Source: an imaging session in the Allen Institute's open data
# One odd grating, two bursts: at rest, V1 answers twice while area LM's total barely rises

A mouse watches the same drifting stripes about two thousand times, and now and then they turn. A common expectation is that the surprise will be signalled by upper-layer neurons that prefer the new angle, and will grow as it passes to higher visual areas. The cortex of this mouse only partly obliged.

In primary visual cortex (V1) of the resting mouse, the turned grating doubled mean activity. Cells tuned near the new angle supplied about half of the increase, but many others joined in, most widely at about the depth of layer 4. The next area, the lateromedial area (LM), changed its total activity much less. When the grating ended, deeper cells in both areas fell into a lull lasting under a fifth of a second, as they often did after any fresh grating. V1 then burst a second time, to a stimulus that was not surprising at all. When the mouse was moving, the second burst disappeared, the LM lull became rare and the two areas responded more alike.

## The circuit and the experiment

V1 receives signals from the eye through the thalamus, chiefly in layer 4, and is reciprocally connected with LM. Neurons in both areas respond less to a stimulus that keeps repeating, which is called adaptation. The harder question is whether they also respond more to a stimulus because it breaks a pattern.

This Allen Institute OpenScope session followed 2,248 neurons for 73 minutes in one four-month-old male mouse. Of these, 1,224 lay in V1 and 1,024 in LM, at four depths per area between 50 and 437 µm. The calcium sensor, jGCaMP8s, was concentrated in cell bodies and expressed in excitatory and inhibitory neurons alike, so the two cannot be told apart. Each cell was sampled about 9.5 times a second. Activity is given as percentage change in fluorescence (ΔF/F), and averages include every cell unless a group is named.

The mouse had no task and was free to run, which it did about 15% of the time. Gratings lasted 0.37 s and were separated by 0.33 s of grey. Three contexts matter here:

- **The oddball sequence.** One grating, the standard, appeared 2,134 times in 27 minutes. It was replaced 35 times each by a grating turned 45°, a grating turned 90°, a frozen grating, or nothing. Below, "oddball" means the two turned gratings.
- **The random mix.** Before and after that sequence, 14 directions, the frozen grating and a blank appeared equally often. Here a turned grating is uncommon but breaks no pattern.
- **Irregular timing.** Later, the standard appeared after gaps of varying length.

Both areas were ordinarily visual. Grating direction mattered to 69% of V1 cells and 57% of LM cells. Cells driven by the standard adapted to it, responding 38% less in V1 and 55% less in LM than they did in the random mix. The comparisons below use trials on which the mouse was still, except those on movement and on single cells. Times run from the logged stimulus onset, which may precede the actual screen change by about 35 ms.

## 1. At rest, V1 amplifies the oddball and LM mostly redistributes its activity

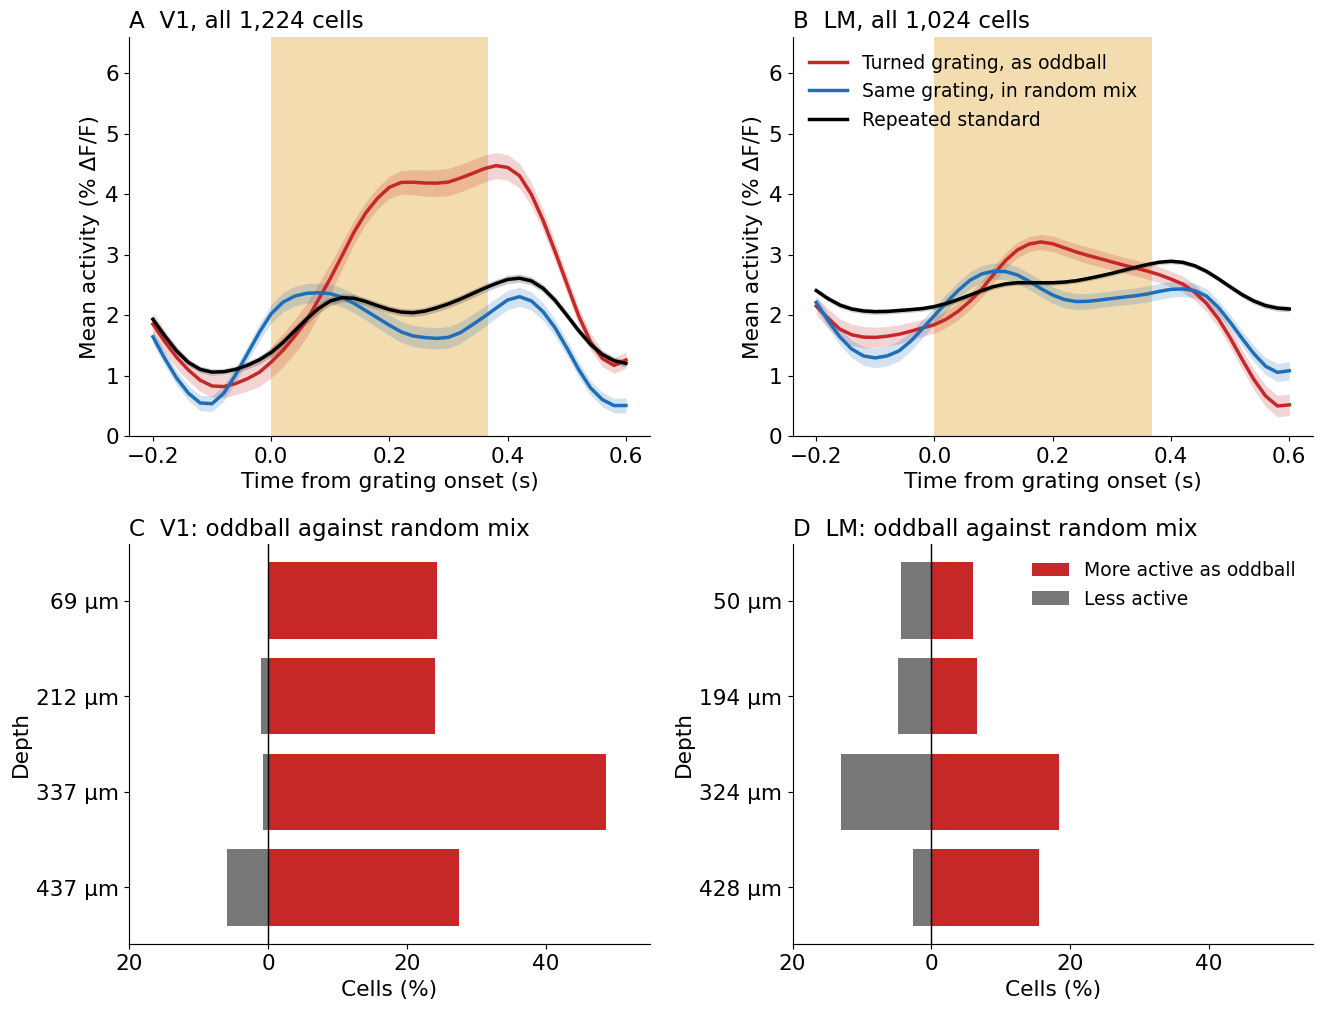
*Top: mean activity with standard errors; the grating is on during the shaded period. Bottom: cells whose response to a turned grating differed significantly between contexts.*

V1 averaged 4.2% during an oddball, against 2.0% for the same gratings in the random mix and 2.3% for the standard. In LM the three values were about 2.9%, 2.4% and 2.7%. A third of V1 cells were significantly more active for the oddball than in the mix, and only 2% were less active. In LM, 11% rose and 6% fell.

LM was far from blind to the change. The pattern across its cells separated oddballs from standards on every held-out trial, as did the pattern in V1. Its flat mean also hid opposite changes. Compared with the standard, an oddball raised activity at 324 µm from 4.0% to 5.7% and lowered it at 50 µm from 2.4% to 1.6%.

The V1 increase was most widespread at 337 µm, probably layer 4, where 49% of cells took part, against 24–27% at the other depths. All four depths began to distinguish oddball from standard between 0.12 and 0.18 s. This differs from electrode recordings in which layer 4 showed adaptation and the extra response to oddballs emerged in layers 2/3 (Gallimore, Ricci and Hamm, 2023 preprint). LM's layer 4 may have been missed (its 324 µm cells were large, as in layer 5), but V1's other depths also outgained LM.

Slow drift does not explain the increase, since the mix gave 1.9% before the oddball sequence and 2.1% after it. The mouse moved more in the oddball sequence (34% of trials against 9%), but the increase remained when it had been still for thirty seconds. Glow from surrounding tissue may inflate the cell counts: subtracting all of it left 17% of V1 cells and 8% of LM cells enhanced, with 337 µm still leading. Depending on how baseline and background were treated, V1's increase was two to seven times LM's.

That contrast belonged mainly to rest, when oddballs exceeded standards by 1.9 percentage points in V1 and 0.2 in LM. On the 20 trials with movement the margins were 0.9 and 0.6, too close to tell apart.

## 2. V1's extra activity spreads well beyond the cells that prefer the oddball

Only 3–4% of V1 cells clearly preferred a given turned grating in a separate series of trials. These cells roughly doubled their response when it was an oddball, from 8% to about 17% for the 90° grating, and supplied 10–15% of V1's extra activity. A wider group, the 29% of cells tuned to within 22.5° of the oddball's orientation, supplied half of it, or 60% with the surrounding glow removed.

Yet even V1 cells tuned to roughly perpendicular stripes became more active, and supplied a fifth of the increase. In LM, the 27% of cells tuned near the oddball supplied about three-quarters of that area's small increase, and those tuned to perpendicular stripes gained nothing.

Two further observations suggest that V1 was being released from a restraint. In the random mix, the turned gratings left V1 as a whole no more active than a blank screen did. And a blank among standards itself raised V1 above a blank in the mix, to 3.2% from 2.0%, although the evidence is modest (p = 0.03). LM showed no such difference.

A plausible mechanism is that a varied stream of full-screen gratings keeps many input pathways adapted and holds V1 down. A single repeated grating lets the other pathways recover, so whatever comes next meets a more excitable network. This would not require V1 to compute a prediction error. Each oddball was also four times rarer than its counterpart in the mix. Matching the time since that grating last appeared left the gap intact (4.1% against 1.6%), but this experiment cannot separate adaptation shared across directions from true surprise.

## 3. The end of a fresh grating sets off a lull in both areas

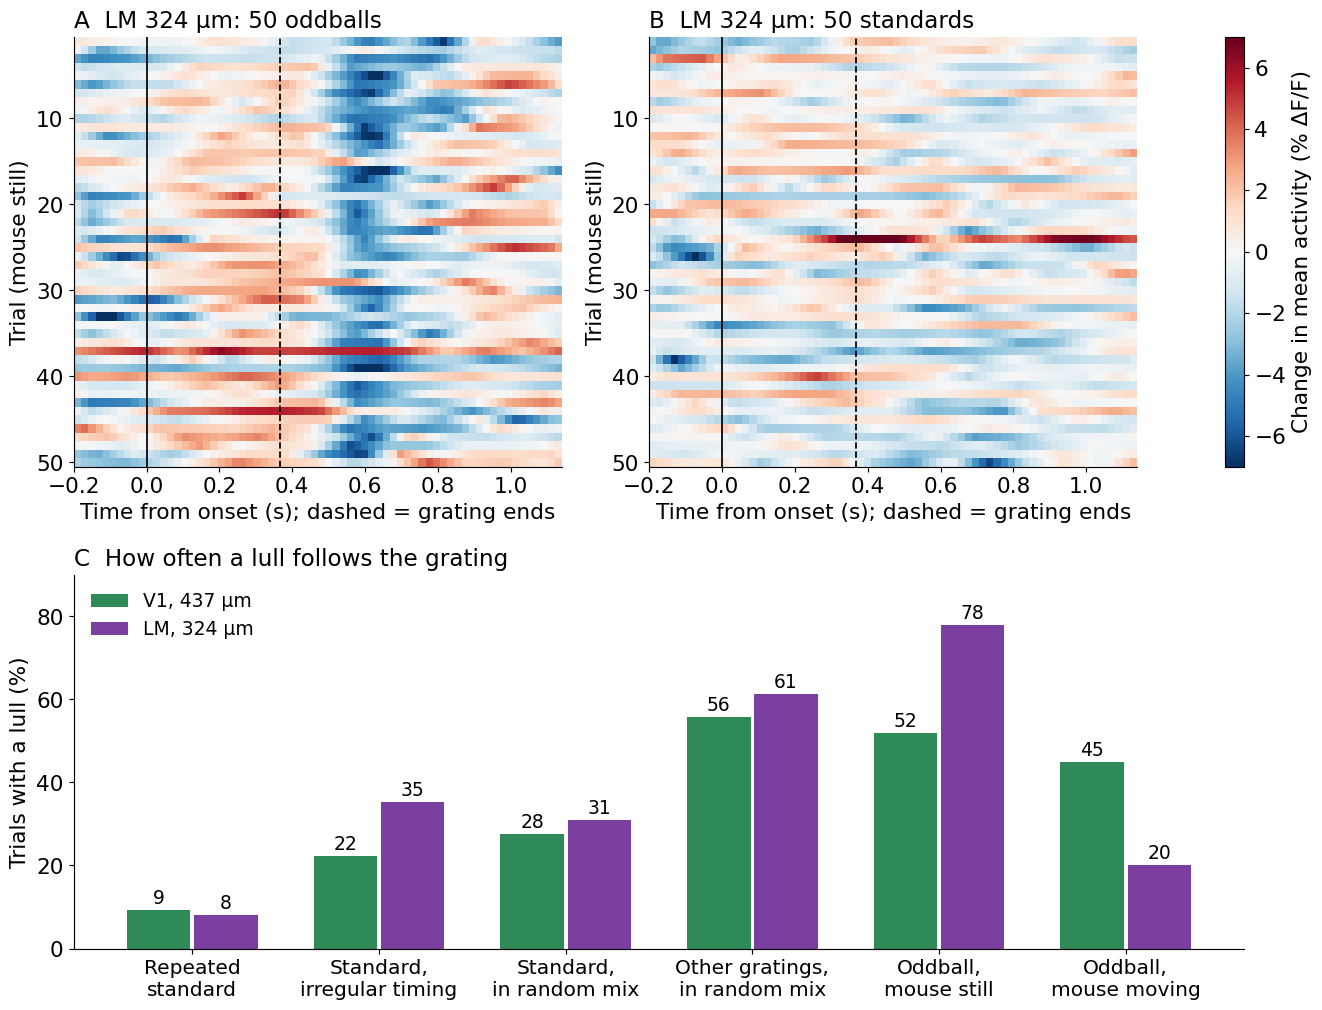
*Top: single trials, each row the mean of 223 LM cells. Bottom: the site with the clearest lull in each area. A lull is counted when activity falls into the lowest 5% of its grey-screen range.*

When a grating in the random mix ended, activity dipped at all eight imaged sites almost together. It was halfway down 0.13–0.16 s after the grating ended, lowest at 0.22–0.26 s, and halfway back by about 0.3 s.

This was more than a response fading away. At the trough, 41% of all cells were significantly below their blank-screen level and 4% were above it (21% and 6% with the surrounding glow removed). Cells that gratings did not excite, which should have recovered when the grating ended, fell further, from 2.1% to 0.6%. Larger responses were not followed by deeper troughs. On single trials the lull stood out best in the deeper cells, and it rarely exceeded the ongoing fluctuations of upper V1.

Where the lull was clearest, repetition nearly abolished it. In LM at 324 µm, a lull followed 78% of oddballs and only 8% of repeated standards, close to the chance rate. In V1 at 437 µm the figures were 52% and 9%. At 212 and 337 µm, however, V1 still dipped after repeated standards, about two-thirds as far as in the mix. An oddball briefly restored the lull: in LM it followed 24% of the first standards after an oddball and 7% of the second.

The lull is not specific to surprise, because 61% of the other gratings in the random mix also produced one in LM, and 56% in V1. The standard direction did so less often (31% in LM), and was already weak before the oddball sequence began. That could reflect an inbuilt directional bias or familiarity from earlier days.

Mouse visual cortex is known to produce 3–5 Hz oscillations that reduce its responsiveness (Einstein and colleagues, 2017), and these have been tied to the loop between thalamus and cortex (Nestvogel and McCormick, 2022). A plausible guess is that the lull is one inhibitory cycle of that rhythm, triggered when a strong, unadapted input is withdrawn. One result does not fit. Similar oscillations are promoted by stimuli made familiar through earlier experience (Gao, Lim and Chubykin, 2021), whereas here the most repeated grating gave the fewest lulls.

## 4. V1 bursts a second time, but only when the mouse is still

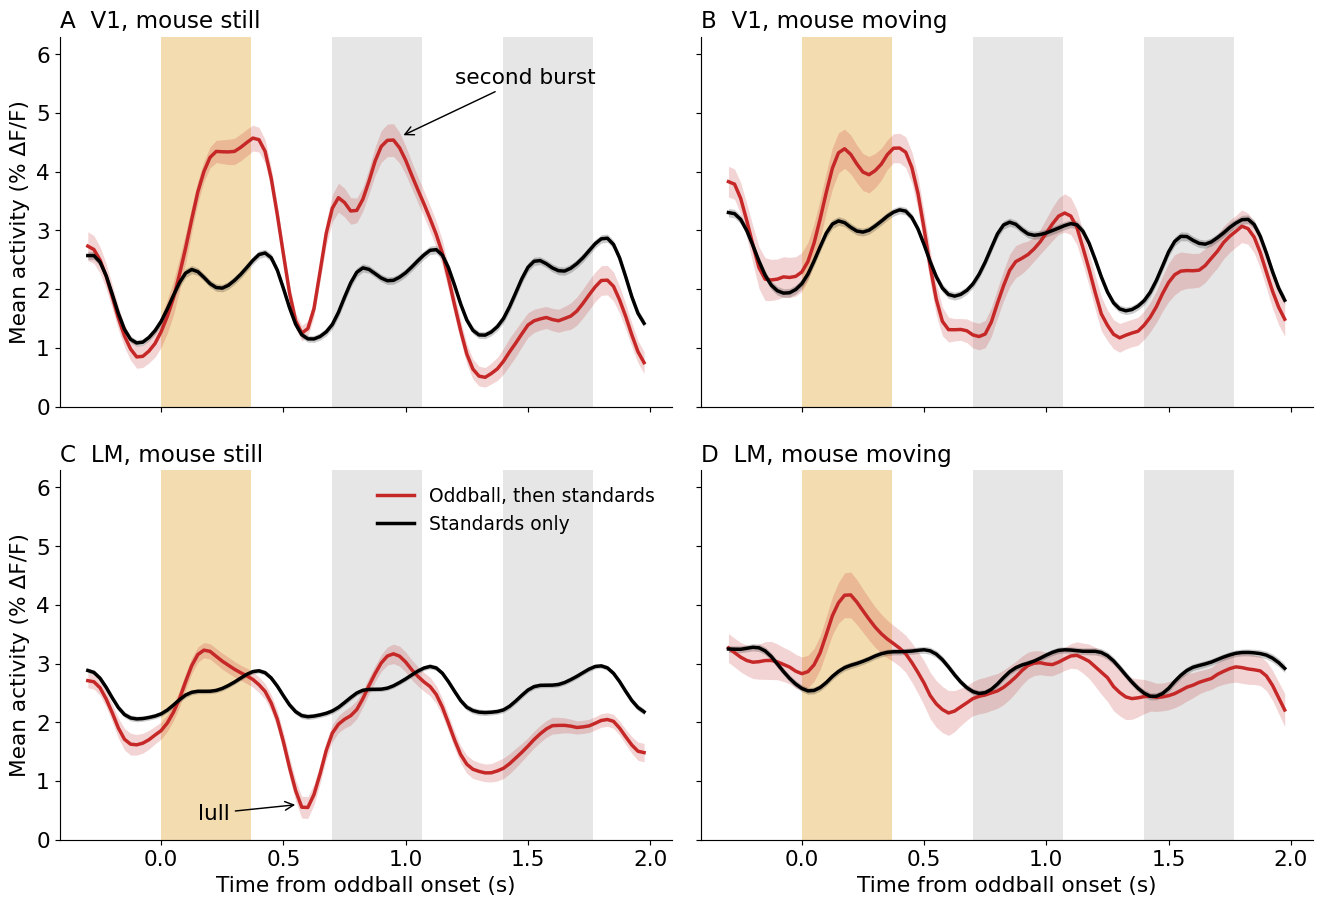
*The orange band marks the oddball, or a standard for the black trace. Grey bands mark the next two standards. There were 47 oddball trials with the mouse still and 17 with it moving. Smoothing blunts the briefest peaks.*

After an oddball, V1 rose again in two steps. The first came about 0.7 s after oddball onset, before the next grating could have reached cortex, and reached 3.9% against the usual 1.4%. The second came during that grating, an ordinary standard, and reached 4.1% against the usual 2.4%. The returning standard thus drew almost as much activity as the oddball had, and 24% of V1 cells were significantly enhanced. The burst came from the upper three depths and was nearly absent at 437 µm. LM's mean hardly changed, at 2.9% against 2.7%.

Cells that the standard normally drives supplied only 19% of this burst, so it is not simply their recovery from adaptation. The same grating following a different one in the mix gave only 2.4%. Then both areas sagged. During the second standard after the oddball, their activity was about 30% below normal. V1 had largely recovered by the third standard, and LM took three to four seconds.

Movement separated the first burst from what followed. In the moving mouse the oddball still brought V1 to about 4%, though from a higher background. The second burst was gone (2.8% against 3.1% for ordinary standards), and the LM lull followed only 20% of oddballs.

One candidate mechanism is a rebound from inhibition that meets the next grating and amplifies it. In the random mix, V1 did rebound from the lull even when no grating followed. Deeper lulls in LM at 324 µm also went with larger V1 bursts (rank correlation 0.35, p = 0.02), though this was the best of eight sites. Against a simple chain, V1's own lull did not predict the burst, was clearest at the depth that did not burst, and largely survived movement (45% of oddballs). Whatever its cause, the standard that follows an oddball is not a neutral baseline in a resting animal.

## 5. Omission responses are slow ramps

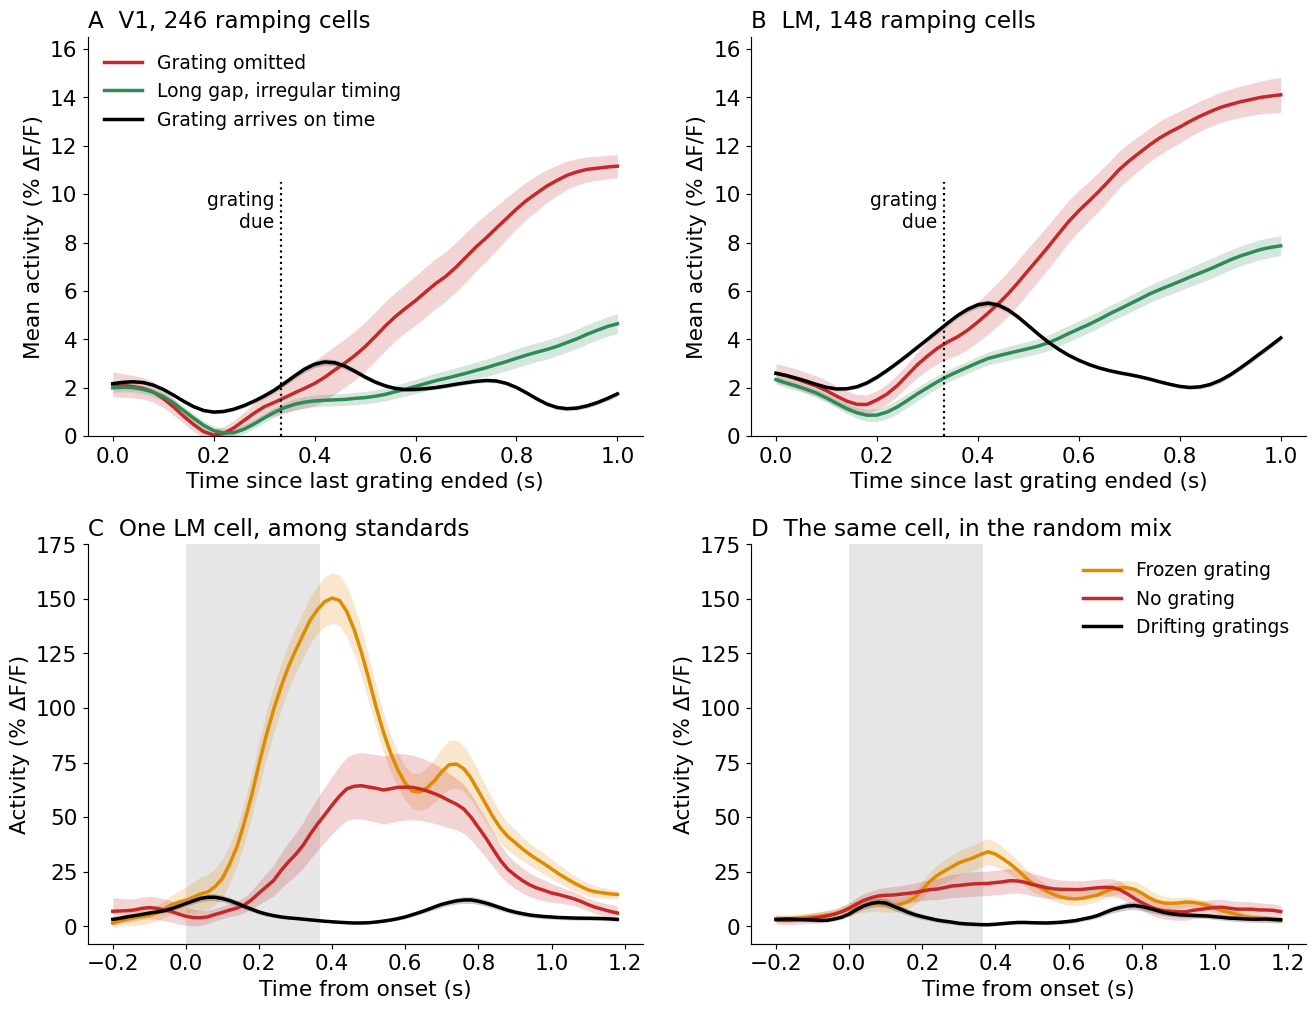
*Top: cells chosen for rising during blanks in the random mix, shown here on other trials. Bottom: the unusual cell described in section 7.*

When a standard was omitted, 24% of V1 cells and 12% of LM cells became more active, mostly late in the gap. They gave no sudden signal at the moment the grating was due. Ramping cells were already climbing out of the preceding dip by then, on ordinary trials too. A grating that arrived on time cut the climb short, and an omission let it continue for another 0.6 s or so. Electrode recordings have shown the same uninterrupted ramp (Nitzan and Buzsáki, 2025), and other imaging work attributes such ramps to relaxation from the previous stimulus (Huang and colleagues, 2026).

Time since the last grating was not the whole explanation here, however. After the same grating and the same 0.7–1.0 s of grey, V1's ramping cells reached 10.3% in the regular sequence but only 3.7% under irregular timing. LM's reached 13.4% and 7.0%. Regular trials were slightly ahead when the grating was due, but most of the difference opened afterwards, so a response to the omission itself cannot be excluded.

These cells are probably suppressed by drifting gratings and escape during grey, at a speed set by recent history. Regular timing alone did little, since blanks in the equally regular random mix brought such cells to only about 5% in V1 and 8% in LM. The irregular block also had frequent long gaps and came later in the session, so the difference is not proof of anticipation.

## 6. Ongoing activity and response order

The session had no long period without stimuli, but the longer gaps supplied 99 seconds of grey screen with the mouse still. During these, the V1 cells at 337 µm fluctuated together most strongly. Their mean pairwise correlation was 0.057, against 0.011–0.029 at the other seven sites. Removing the surrounding glow at least halved these values but left 337 µm in the lead. During the standards, running cut the shared fluctuation at that depth from 0.087 to 0.019.

Pairs that fluctuated together on grey also tended to do so from one standard to the next (correlations of 0.19–0.35 across sites). Shared direction preference had little to do with it (0.02–0.08). Ongoing activity therefore looks like a common change in excitability, strongest at the depth where the oddball recruited most cells. But the cells that followed the population most closely were only slightly more enhanced by oddballs (0.22 at 337 µm). The oddball burst is not just a replay of the spontaneous pattern.

Individual cells also kept consistent timing for a given grating. Among 404 strongly driven cells, most reached half their peak between 0.11 and 0.29 s, and their order was preserved across half an hour (rank correlation 0.67). The median was 0.17 s in LM and 0.21 s in V1. But the order dissolved when the same stripes drifted the opposite way (0.1). These times therefore probably reflect when a stripe enters each cell's receptive field, more than the route that signals take through cortex.

## 7. A few LM cells answer frozen and missing gratings

LM's flat average hid the most striking single cells. One, at 194 µm, responded to 31 of 35 frozen gratings, 10 of 35 omissions and none of the 70 turned gratings, counting responses larger than 99% of those to standards. A frozen grating raised its fluorescence by 108% among standards but by only 23% in the random mix. A second cell at that depth behaved similarly, with 47% against 11%.

Six cells responded to at least half the frozen gratings and a quarter of the omissions while largely ignoring turned gratings. All six were in LM, though only those two depended so strongly on context. They were picked from thousands, so their effect sizes are likely to be flattering. Such cells also changed over the session, answering frozen gratings about twice as strongly in the second random mix as in the first.

They may be the extreme of a general tendency: 55% of omission-responsive cells also responded to frozen gratings, against 18% of other cells. A cell that is held down by visual motion and excited by stationary stripes would behave much like this.

## What this adds up to

In this mouse at rest, the response to a broken pattern was a sequence of population events lasting several seconds: a broad V1 burst, a lull, a second V1 burst and a sag in both areas. Adaptation, inhibition and rebound could account for most of the sequence, although none was tested directly.

This is one session, with one patch of each area. The two patches viewed parts of the screen about 30–40° apart, layers are inferred, and neither pupil size nor eye position was available. The contrast between V1 and LM is well supported for these two populations at rest. Whether it holds for the areas in general needs other mice.

